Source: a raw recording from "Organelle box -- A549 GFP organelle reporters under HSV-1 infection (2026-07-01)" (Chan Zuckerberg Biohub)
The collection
Live A549 human lung adenocarcinoma cells, each well carrying one GFP-tagged organelle marker, are filmed uninfected or with mCherry-tagged herpes simplex virus 1 (HSV-1), as a general record of organelles and cell state. Nobody chose this field for what it shows, so it may be uneventful.

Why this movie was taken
It is one of 16 fields with the CLTA marker and virus at MOI 3; 9 uninfected fields (well A6) are the control. Four panels show one field. Top left: GFP-CLTA (clathrin-coated vesicles), a maximum projection that may not span the cells' whole depth. Top right: label-free phase, one plane. Bottom left: viral mCherry, which fills infected cells, one plane. Bottom right: Hoechst (DNA), one plane. Spinning-disk confocal, 0.351 µm per pixel. Only 7 frames, at 0, 3, 6, 9, 12, 15 and 18 h after virus was added; cells can move, divide or detach unseen between frames. Fluorescence is shown at gamma 0.7 with fixed contrast, and the brightest parts can saturate. Bleaching, drift and focus are not corrected. Fields of one well may overlap and are not independent replicates.

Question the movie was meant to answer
Do the clathrin marker, cell shape, viral mCherry and DNA stain change over 18 h after virus is added, and if so when and in which cells?

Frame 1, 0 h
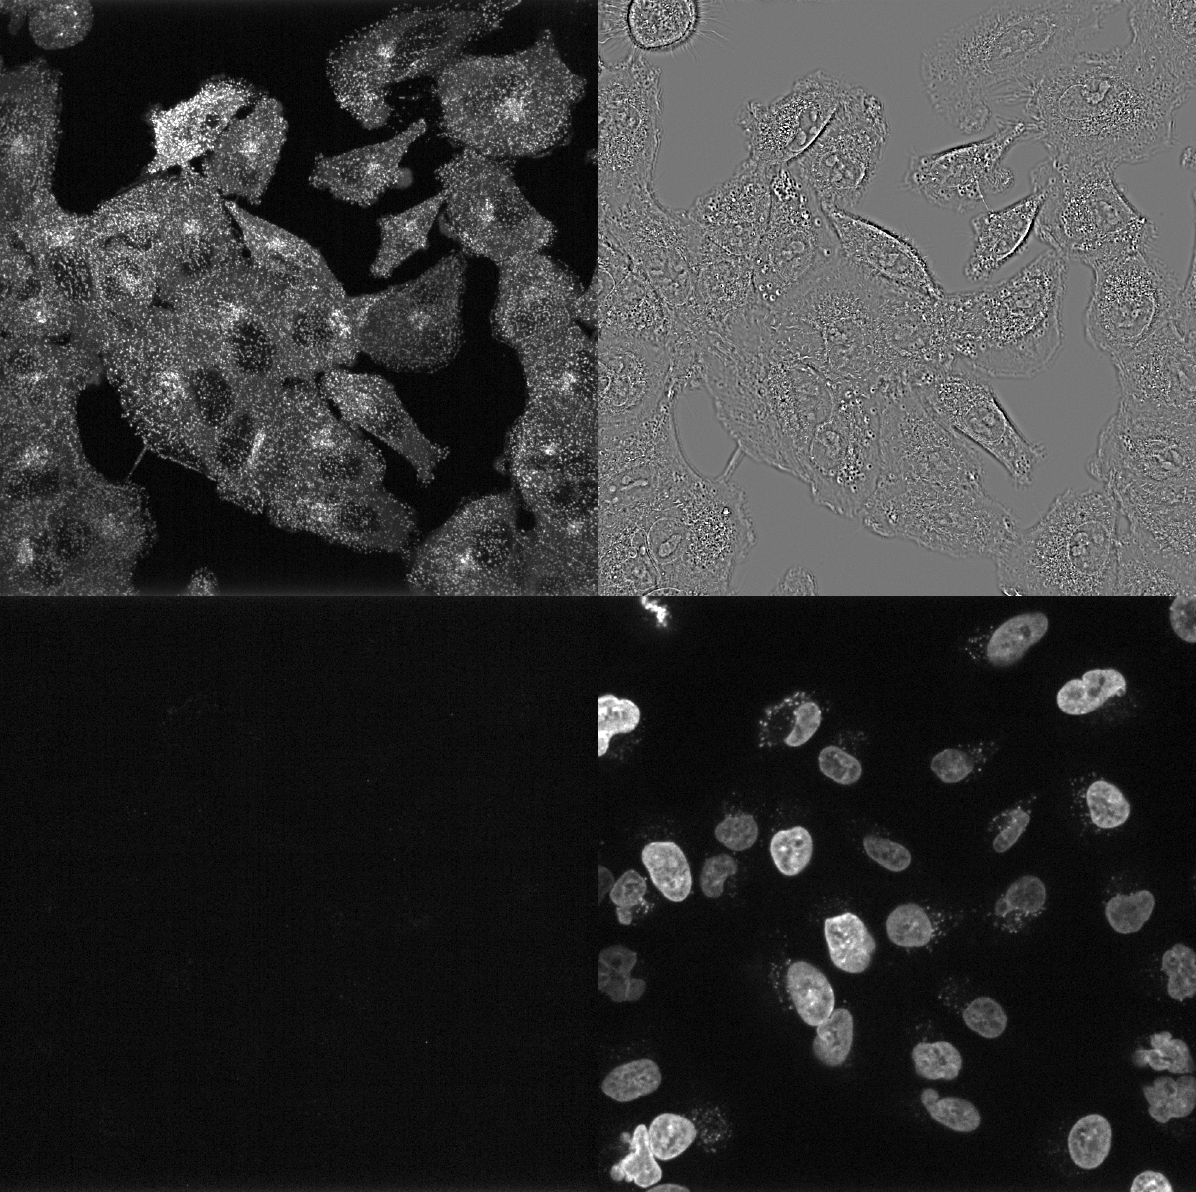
These A549 cells are running ordinary clathrin traffic, with no sign yet of viral gene expression. Clathrin light chain A is part of the triskelions that assemble into coats. At the plasma membrane the coats bud endocytic vesicles, and at the trans-Golgi network and endosomes they sort cargo. Both pools are probably visible: GFP-CLTA forms fine puncta scattered across each spread cell, plus a brighter cluster beside many nuclei, where Golgi and recycling endosomes usually sit. One cell at the upper edge of the main island carries much more GFP-CLTA than its neighbours, so expression differed between cells before infection could act.

The cells are flat, in islands with intact edges and open gaps. One rounded cell with radiating fibres contains a compact, bright bar of DNA, most likely a mitotic cell with condensed chromosomes. Other nuclei are mostly smooth ovals with textured chromatin, though several are lobed. Hoechst also marks cytoplasmic specks beside some nuclei, perhaps dye held in lysosomes, already present at the start.

Viral mCherry is at background, as expected before HSV-1 has delivered its genome and expressed the reporter. At MOI 3, random uptake would leave about 5% of cells uninfected, and the rest could light up at different times. In other work, HSV-1 reorganises nuclei, Golgi and cell shape; this movie asks whether clathrin changes too.

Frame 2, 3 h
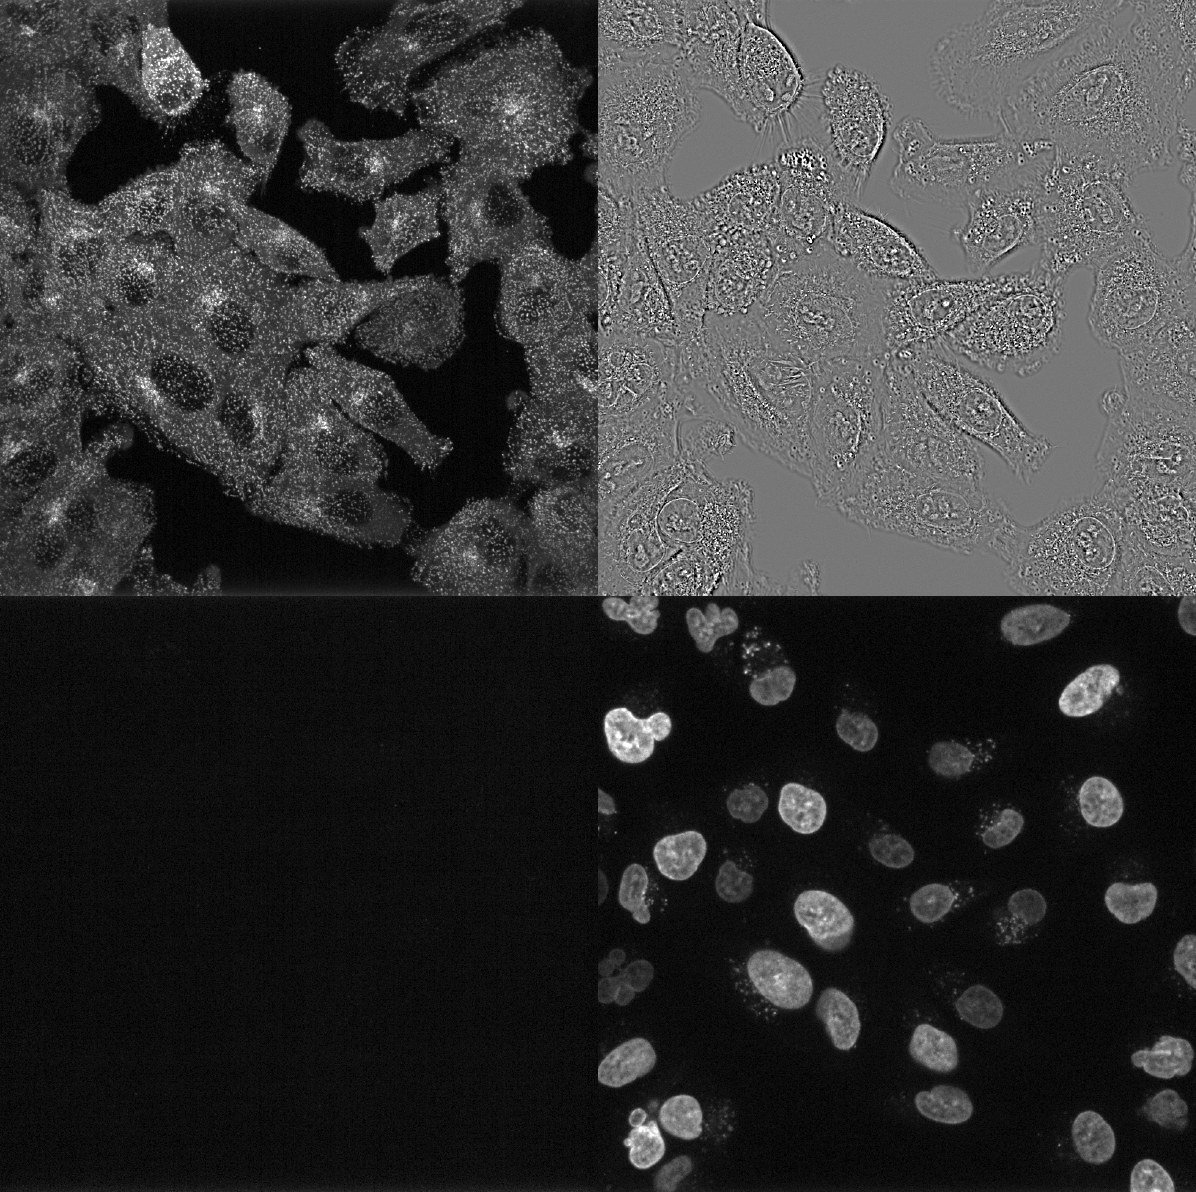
Infection is still silent at the reporter level: viral mCherry stays at background in every cell. At 3 h in other work, HSV-1 has usually entered and begun immediate-early transcription, but detectable fluorescent protein also needs translation, maturation and accumulation. The dark channel therefore cannot tell which cells are infected.

Clathrin traffic looks maintained. GFP-CLTA still forms scattered puncta and juxtanuclear clusters, with no consistent loss or coarsening.

The visible changes are ordinary motility and division. The strongly GFP-CLTA-expressing cell has left the main island, moving up and away from its former partner; it is now compact, with thin fibres at its edge, and its Hoechst specks have travelled with it. The mitotic cell's DNA bar is gone, and two lobed nuclei now lie nearby in flat cells. They are probably its daughters, their shape perhaps reflecting imperfect segregation, although arrival from outside the field cannot be excluded. Other nuclei change outline modestly but keep their chromatin texture, and lobing predates infection, so nuclear shape alone is not evidence of virus here.

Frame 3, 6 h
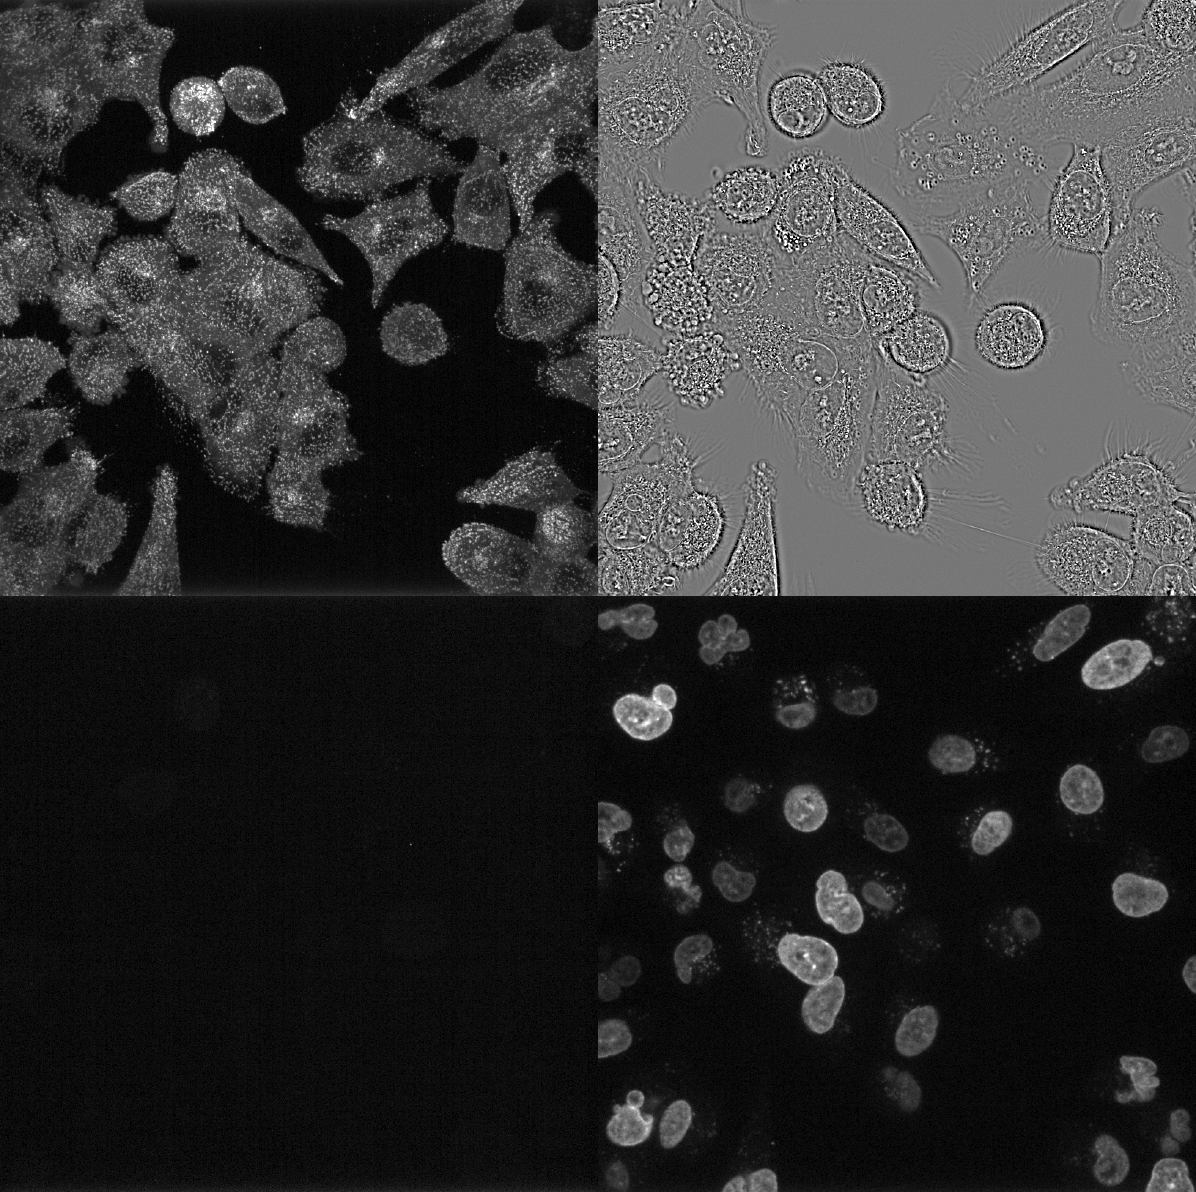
Many cells are losing their spread shape, and the viral reporter is barely emerging, which fits an early HSV-1 cytopathic effect. Cells cover about 65% of the field, down from 77% at 3 h, whereas two uninfected fields keep spreading over the same interval, so this is not ordinary behaviour of filmed A549 cells. Several have rounded or narrowed, leaving retraction fibres and wider gaps in the islands, while others stay flat. This is probably adhesion loss and actomyosin contraction; HSV-1 rounds cells and breaks their contacts in other work (PMC10317221). The rounded cells with visible DNA have interphase nuclei, so mitosis does not explain most of the rounding. Two cells on the island's left side bleb heavily, one with an irregular, fragmented-looking nucleus, suggesting stress or death whose cause the movie cannot assign.

Viral mCherry is just above background in about four cells, including the rounded strong GFP-CLTA cell and the isolated round cell right of the island. Most are rounded or contracted, yet an equally round cell at the island's right edge stays at background, so thickness alone does not explain the signal.

Clathrin puncta persist, and flat cells keep juxtanuclear clusters, though fewer are distinct across the field than at 3 h. Denser GFP-CLTA in rounded cells probably reflects projection through a taller cell. Most nuclei keep textured chromatin, with rims no more frequent than at the start, so viral remodelling of nuclei is not yet evident.

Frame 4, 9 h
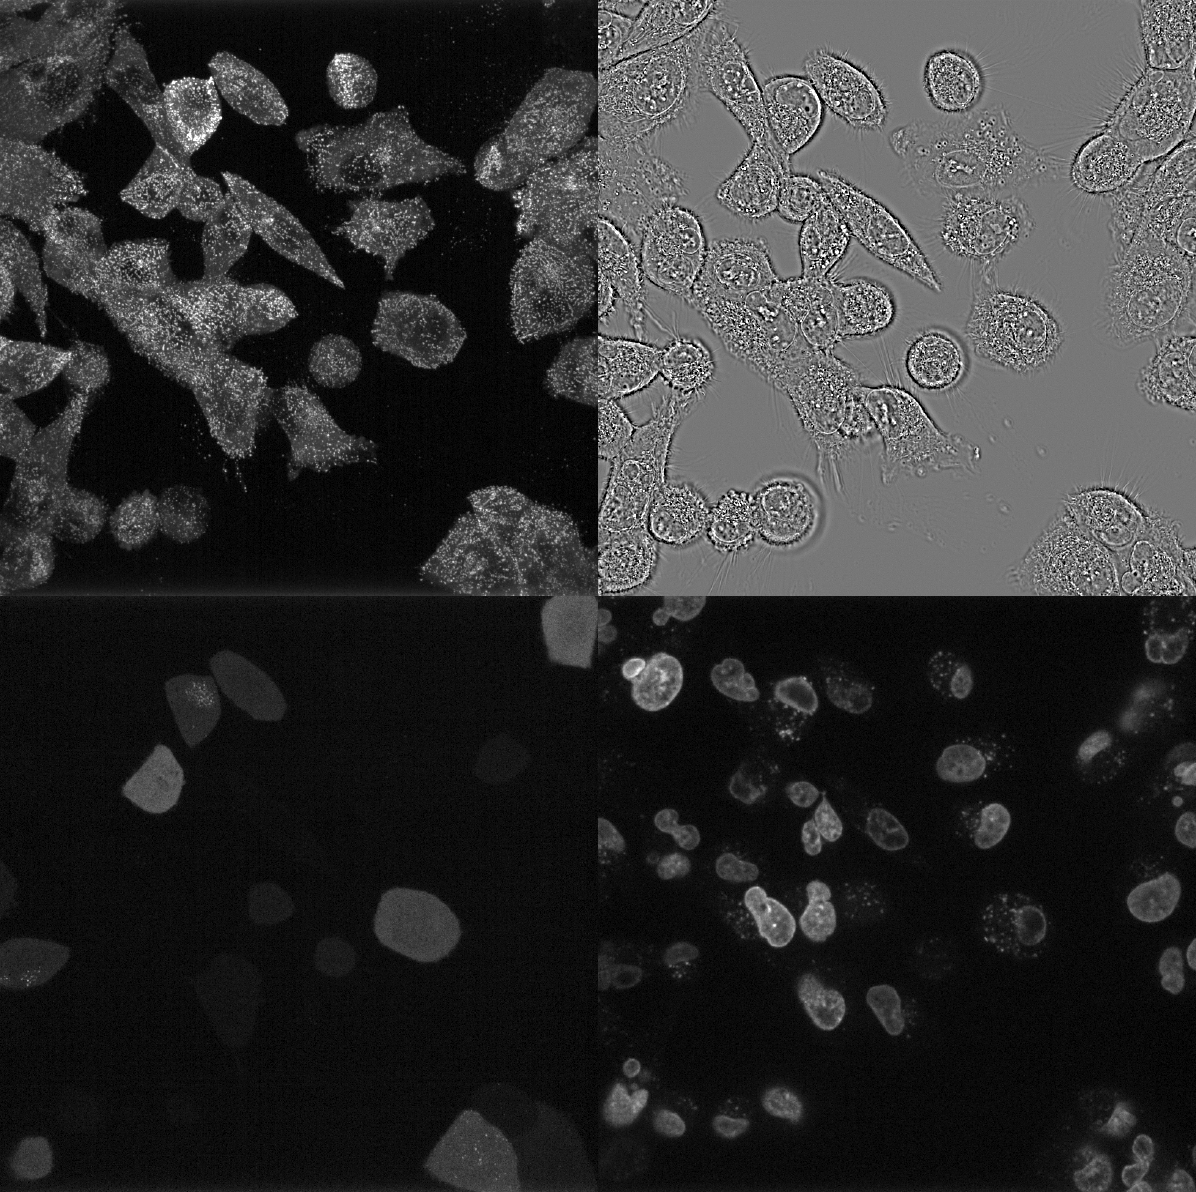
The HSV-1 reporter has now clearly switched on, cell by cell. Viral mCherry fills about eight cells, is weak in about as many and remains near background elsewhere, probably because genome delivery and expression start at different times and doses. The four cells barely above background at 6 h are all clearly positive, so those faint signals were real onset.

Rounding no longer tracks reporter level, which weakens the 6 h association: the isolated round cell right of the island has respread while becoming strongly mCherry-positive, whereas a smaller round neighbour is only faint. The main island has loosened, its cells narrowing and leaving clathrin-positive remnants, and cell cover has fallen to about half the field while uninfected fields keep filling. The heavy blebbing on its left has subsided, so it may not have meant death.

Clathrin puncta persist even in bright mCherry cells, but juxtanuclear clusters are less distinct in several cells, including some with little reporter. Uninfected cells keep theirs. Golgi dispersal is possible, as HSV-1 causes it in other cells (PMC5572415); shape change could also do this.

Several mCherry-positive nuclei, including the respread cell's, have dim interiors and brighter rims, consistent with viral replication compartments pushing host chromatin outward, as in other cells (PMC6832731), though one Hoechst plane cannot prove it.

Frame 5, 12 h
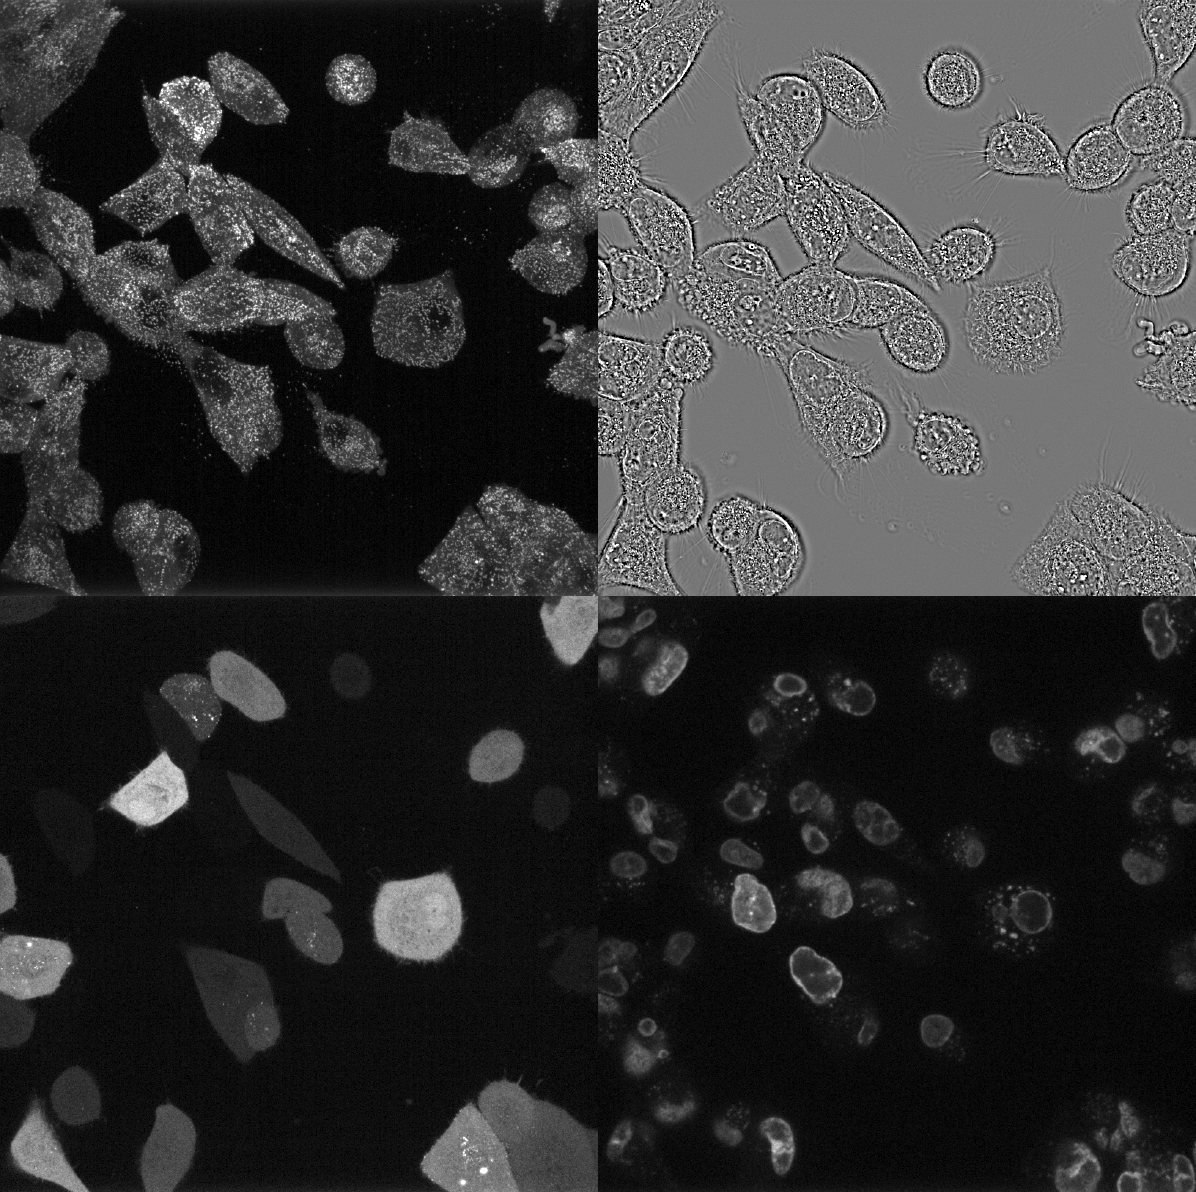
HSV-1 gene expression is spreading through the population and intensifying. The cells positive at 9 h are much brighter, led by the polygonal cell below the strong GFP-CLTA cell and by the respread cell. The spindle-shaped cell and two cells now touching at the island's right end, all faint at 9 h, have risen about four-fold; one of that pair is the small round cell, which has joined the island. Newly lit cells include the narrow one beside the strong GFP-CLTA cell. This looks more like delayed onset than a second round, though the movie cannot separate them. Bright mCherry spots in several cells may be reporter held in lysosomes.

More nuclei now have a sharp Hoechst rim around a dim interior, strengthening the case for replication compartments pushing host chromatin outward; focus and bleaching could add to the dimming. In the respread cell mCherry is now about 20% brighter in the nucleus than around it, having been even at 9 h.

Contraction continues without matching reporter level: the right-hand island has broken into rounded cells, and an almost mCherry-negative cell below the main island has shrunk and blebs, while the brightest cell stays spread. Stress or infection below detection could explain this.

Clathrin coats persist. The respread cell keeps puncta of much the same density and contrast as at 9 h. In the bright polygonal cell GFP-CLTA has dimmed somewhat but the puncta stay distinct; flattening or reduced host protein synthesis could explain it.

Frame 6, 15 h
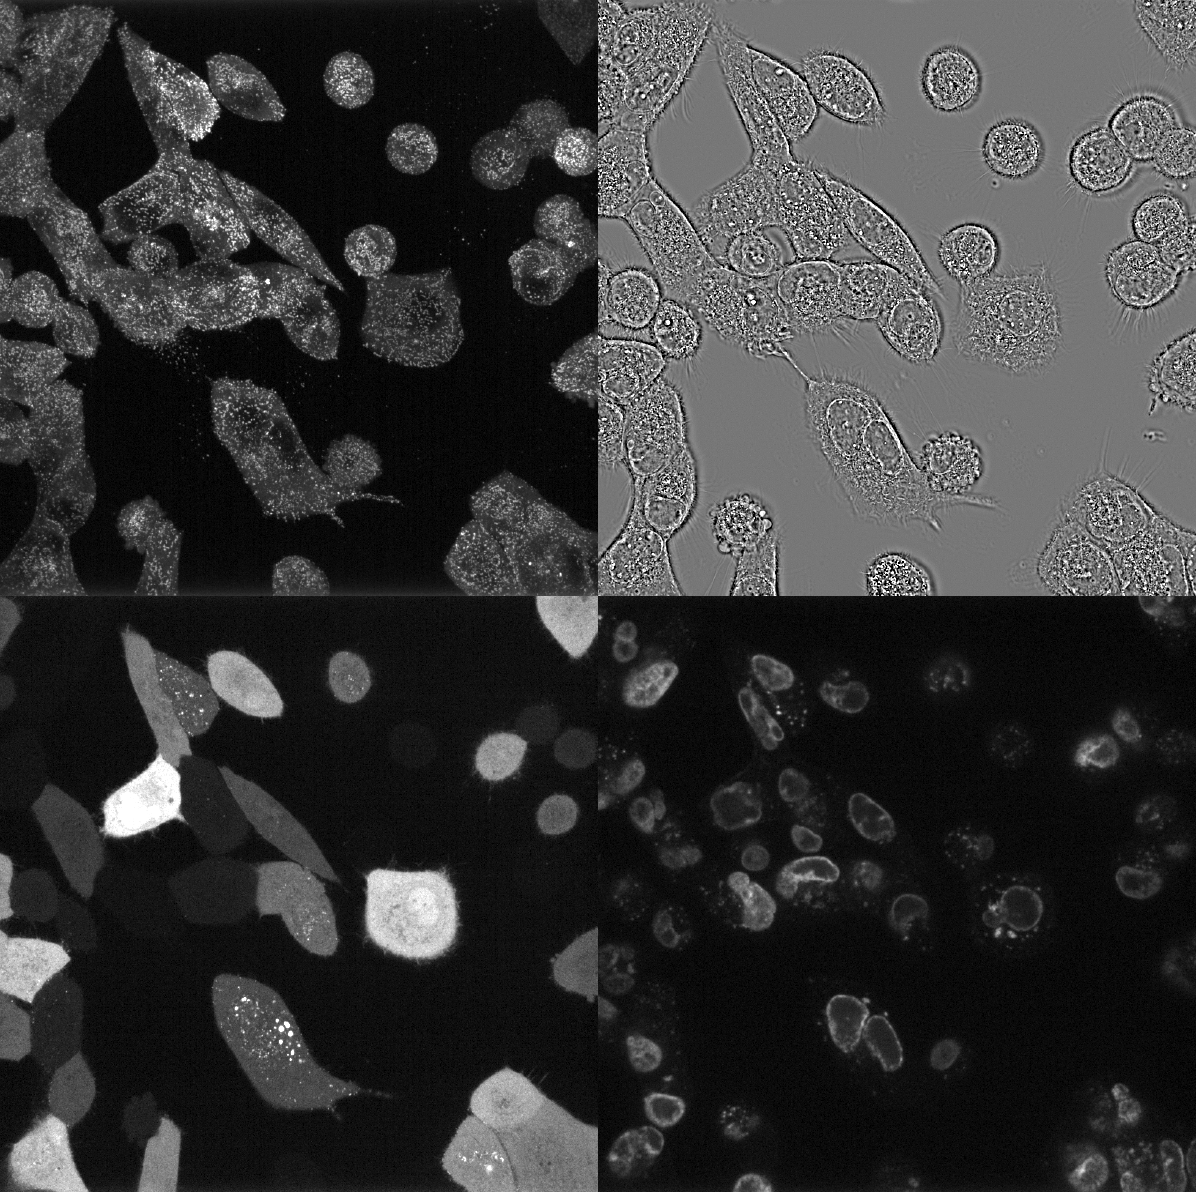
Infected cells keep accumulating viral protein, and two neighbours have probably fused. Below the main island, a sharp mCherry step separated a large cell from a smaller rounded one at 12 h. One continuous reporter-filled body now holds two Hoechst-rimmed nuclei side by side. HSV-1 glycoproteins can drive such fusion in other work, though overlap or unseen movement remains possible. At the island's right end, two positive cells with a visible boundary at 12 h now share even mCherry with no clear border, a second, less certain candidate. The first body holds several enlarged mCherry spots and many small ones, mostly around and over its nuclei, perhaps reporter collecting in lysosomes or autophagic vesicles.

Reporter expression strengthens in the narrow cell beside the strong GFP-CLTA cell and in the isolated round cell above, while several central-island cells become faintly positive, supporting staggered onset. In the respread cell, mCherry remains brighter in the nucleus than around it, the nucleus still rimmed by chromatin.

Contraction is not one-way: the central island has respread and rejoined, while an almost mCherry-negative cell to its right has rounded and the shrunken cell still blebs. Clathrin puncta persist in the probable fused cell and the brightest polygonal cell, so coats are not broadly lost.

